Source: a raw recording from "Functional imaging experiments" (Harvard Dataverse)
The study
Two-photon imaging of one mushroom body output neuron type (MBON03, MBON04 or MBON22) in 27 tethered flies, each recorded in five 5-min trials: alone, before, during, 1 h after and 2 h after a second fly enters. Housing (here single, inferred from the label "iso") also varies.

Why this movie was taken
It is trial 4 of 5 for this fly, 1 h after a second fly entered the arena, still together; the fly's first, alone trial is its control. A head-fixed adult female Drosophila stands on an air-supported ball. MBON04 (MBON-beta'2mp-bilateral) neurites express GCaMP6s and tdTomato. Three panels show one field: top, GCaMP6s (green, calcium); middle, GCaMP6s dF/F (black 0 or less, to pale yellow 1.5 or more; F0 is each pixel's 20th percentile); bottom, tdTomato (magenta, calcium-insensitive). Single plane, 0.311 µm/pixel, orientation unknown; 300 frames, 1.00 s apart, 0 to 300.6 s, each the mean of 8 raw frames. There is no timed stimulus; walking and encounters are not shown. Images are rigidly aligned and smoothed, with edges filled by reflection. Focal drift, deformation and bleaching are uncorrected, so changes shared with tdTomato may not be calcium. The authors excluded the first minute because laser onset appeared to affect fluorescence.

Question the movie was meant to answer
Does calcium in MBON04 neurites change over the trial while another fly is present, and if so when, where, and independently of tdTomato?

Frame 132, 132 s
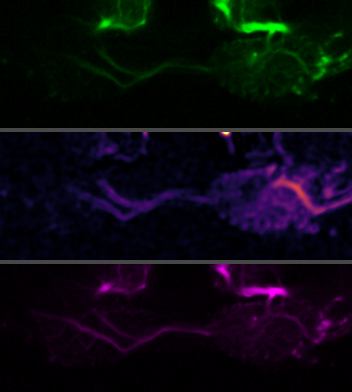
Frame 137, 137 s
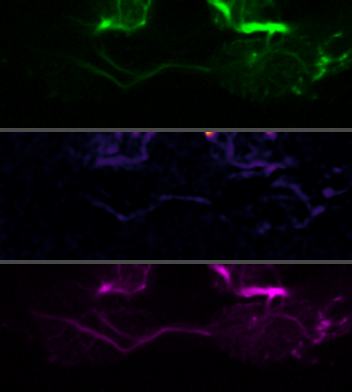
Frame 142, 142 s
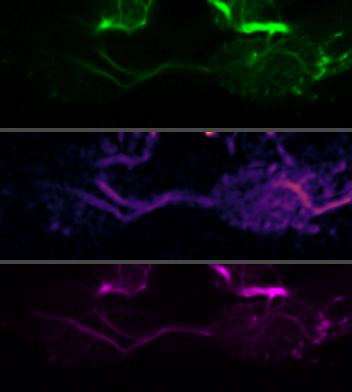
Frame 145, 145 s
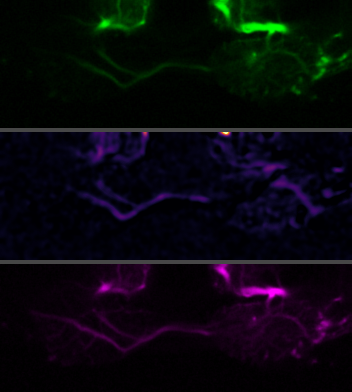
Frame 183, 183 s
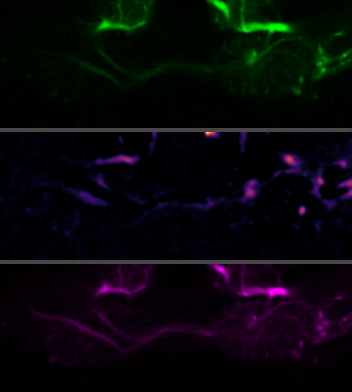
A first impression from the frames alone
Dips below the usual calcium floor each end in a bilateral rise within about 1 to 3 s. The notes list four spells when the crossing and far-side neurites fall about 10 to 25% below their usual floor while tdTomato falls much less or stays steady: 125-129, 146-147, 226-233 and 271-275 s. Each runs almost directly into a transient that includes the fibres: 132, 149, 234 and 277 s. The notes treat the dips and the rises separately. Inference: a pause in background firing, perhaps from inhibition, may be followed by rebound or release. Alternatively, a shared up/down state may drive both. Caution: rises are frequent, so some dip-to-rise sequences are expected by chance. The rise after the 226-233 s dip was weak, so dip length does not simply predict rebound size. dF/F clips at zero, so the dips show only as black.

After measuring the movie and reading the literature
Calcium dips precede prompt rises; rebound unproven
In one fly's memory-output neuron, calcium fell below its usual low level in five spells and rose again within about 2 seconds each time; some tests say this is sooner than chance and others do not, and whether inhibition and rebound cause it is untested.

What would settle the mechanism, membrane voltage, inhibition and matched behaviour, is not in these data, and all five trials are one fly.

The dips are real. In the shorter crossing branch GCaMP6s falls to 0.80-0.92 of its floor in the four named spells and in the far-side neurites to 0.87-0.95, with tdTomato at 0.97-1.03. The tdTomato channel alone gives no dip by the same detector. A fifth spell, 69-71, was missed. The long branch, shared stretch and arbor dip little or inconsistently; the trunk at 226-233 is largely focus or motion. Single-plane imaging, smoothing and 8-frame averaging cannot easily make multi-frame dips in one channel only, but averaging to 1 s blurs the true wait, residual motion remains, and a percentile floor always leaves some frames below it.

After 5 of 5 spells a rise comes within 2 s of dip end; the automatic detector, which splits one spell, counts 5 of 6 within 3 s. In the other four trials 8 of 10 dips are followed within 4 s, but 0 of 1 in 'before' and 1 of 2 at 2 h.

Is that sooner than chance? The tests disagree. In this movie, phase-randomised surrogates (P 0.124) and shifted onsets (P 0.126) say no, though other thresholds gave P 0.027-0.047. AR(2) block-shuffled surrogates say yes: 0.83 within 3 s against 0.38, P 0.012. Pooled trials also favour prompt rises after deep dips (p 0.003), though at the 0.92 threshold against AR(2) only marginally (P 0.066).

Is the rise larger? At the 0.92 threshold, not detectably (1.22 vs 1.18, P 0.164); at 0.90 it is (1.27 vs 1.17, P 0.020). Power was 0.92 for an added 0.15 but only 0.63 for 0.10, so a small rebound could hide. Pooled, deep excursions were followed by higher peaks than shallow ones (p 0.004).

Against a purely forward effect, the previous burst ended only 2-5 frames before 5 of 5 spells, and trough depth relates to the preceding peak about as much as the next under two of three floors. I first attributed forward asymmetry to fast-rise/slow-fall shape, but this movie falls as steeply as it rises, so that does not serve here.

I lean to a shared up/down state with quick switches (about 0.6), with rebound or release at about 0.25; both are inference. Dips occur before any second fly entered, so they do not need company. The nearest paper I opened, PMC4637407, images this MBON group under dopaminergic stimulation; spontaneous dips are not in the passages read, nor in the record.

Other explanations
(1) Rebound or release after a pause, about 0.25. For: the AR(2) wait results above; pooled five trials, deep excursions followed sooner (<=3 s 0.91 vs 0.61, p 0.003) and higher (1.33 vs 1.19, p 0.004) than shallow ones; pooled waits beat phase surrogates at most settings; alone P 0.020 and 0.016, during peak P 0.034; threshold 0.90 pooled forward-minus-backward fraction P 0.022, 0.95 P 0.036; depth-next relation survives conditioning on prior 20 s activity (partial -0.27 to -0.33). Against: at 0.92 the asymmetry is not significant (P 0.14 this movie, 0.194 pooled), peaks are ordinary, and before and 2h do not follow the pattern well. (2) Fast-rise/slow-fall shape of the signal. It may explain forward/back differences in alone, before and during, but this movie's skew is small (0.34) and its steepest 3 s fall (-0.55) exceeds its steepest rise (0.47), so it does not explain this movie. (3) Focus/motion, about 0.05 for branch dips: no tdTomato dip here. (4) Percentile floor: some frames always lie below it; troughs persist with movie-wide and linear floors. (5) Walking or encounters gating both phases: untestable.

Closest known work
Nearest opened: PMC4637407 (passages): GCaMP6m imaging of γ5β'2a/β'2mp/β'2mp_bilateral MBONs, showing rises to dopaminergic (PAM) stimulation. Same neuron group; differs in being evoked, with no pauses or dip-to-rise timing in the passages read. What is left as new is only the spontaneous dips and their prompt rises, in one fly. PMC5800849 (passages): M6 (MBON-γ5β'2a)-aSP13 recurrent circuit with persistent activity; male courtship memory, a different MBON. PMC4416108 (passages): M4/M6 MBONs in olfactory memory; passages read show no rebound or spontaneous activity. PMC10945696 (passages): MBON04 drivers and connectivity, no calcium dynamics. PMC10588983: no match for rebound, spontaneous or offset. PMC7582864 (abstract only): social activation of γ lobe.

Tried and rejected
Earlier draft said waits were ordinary and rebound not supported; a wait test against AR(2) surrogates, run on rechecking, went against that and the verdict was narrowed to 'cannot tell'. Upward-crossing troughs gave pooled depth-next -0.37 (p 0.002) and depth-prev +0.14; peak-to-peak troughs gave positive correlations both ways and no asymmetry beyond surrogates, so the sign depends on trough definition. The fraction <=3 s against phase surrogates detected 0 of 60 planted rebounds at one setting, so its non-significant results are weak. Peak test power is graded: this movie 0.30 for +0.05, 0.63 for +0.10, 0.92 for +0.15; so rebounds below about 0.15 could be missed. First script failed on import.

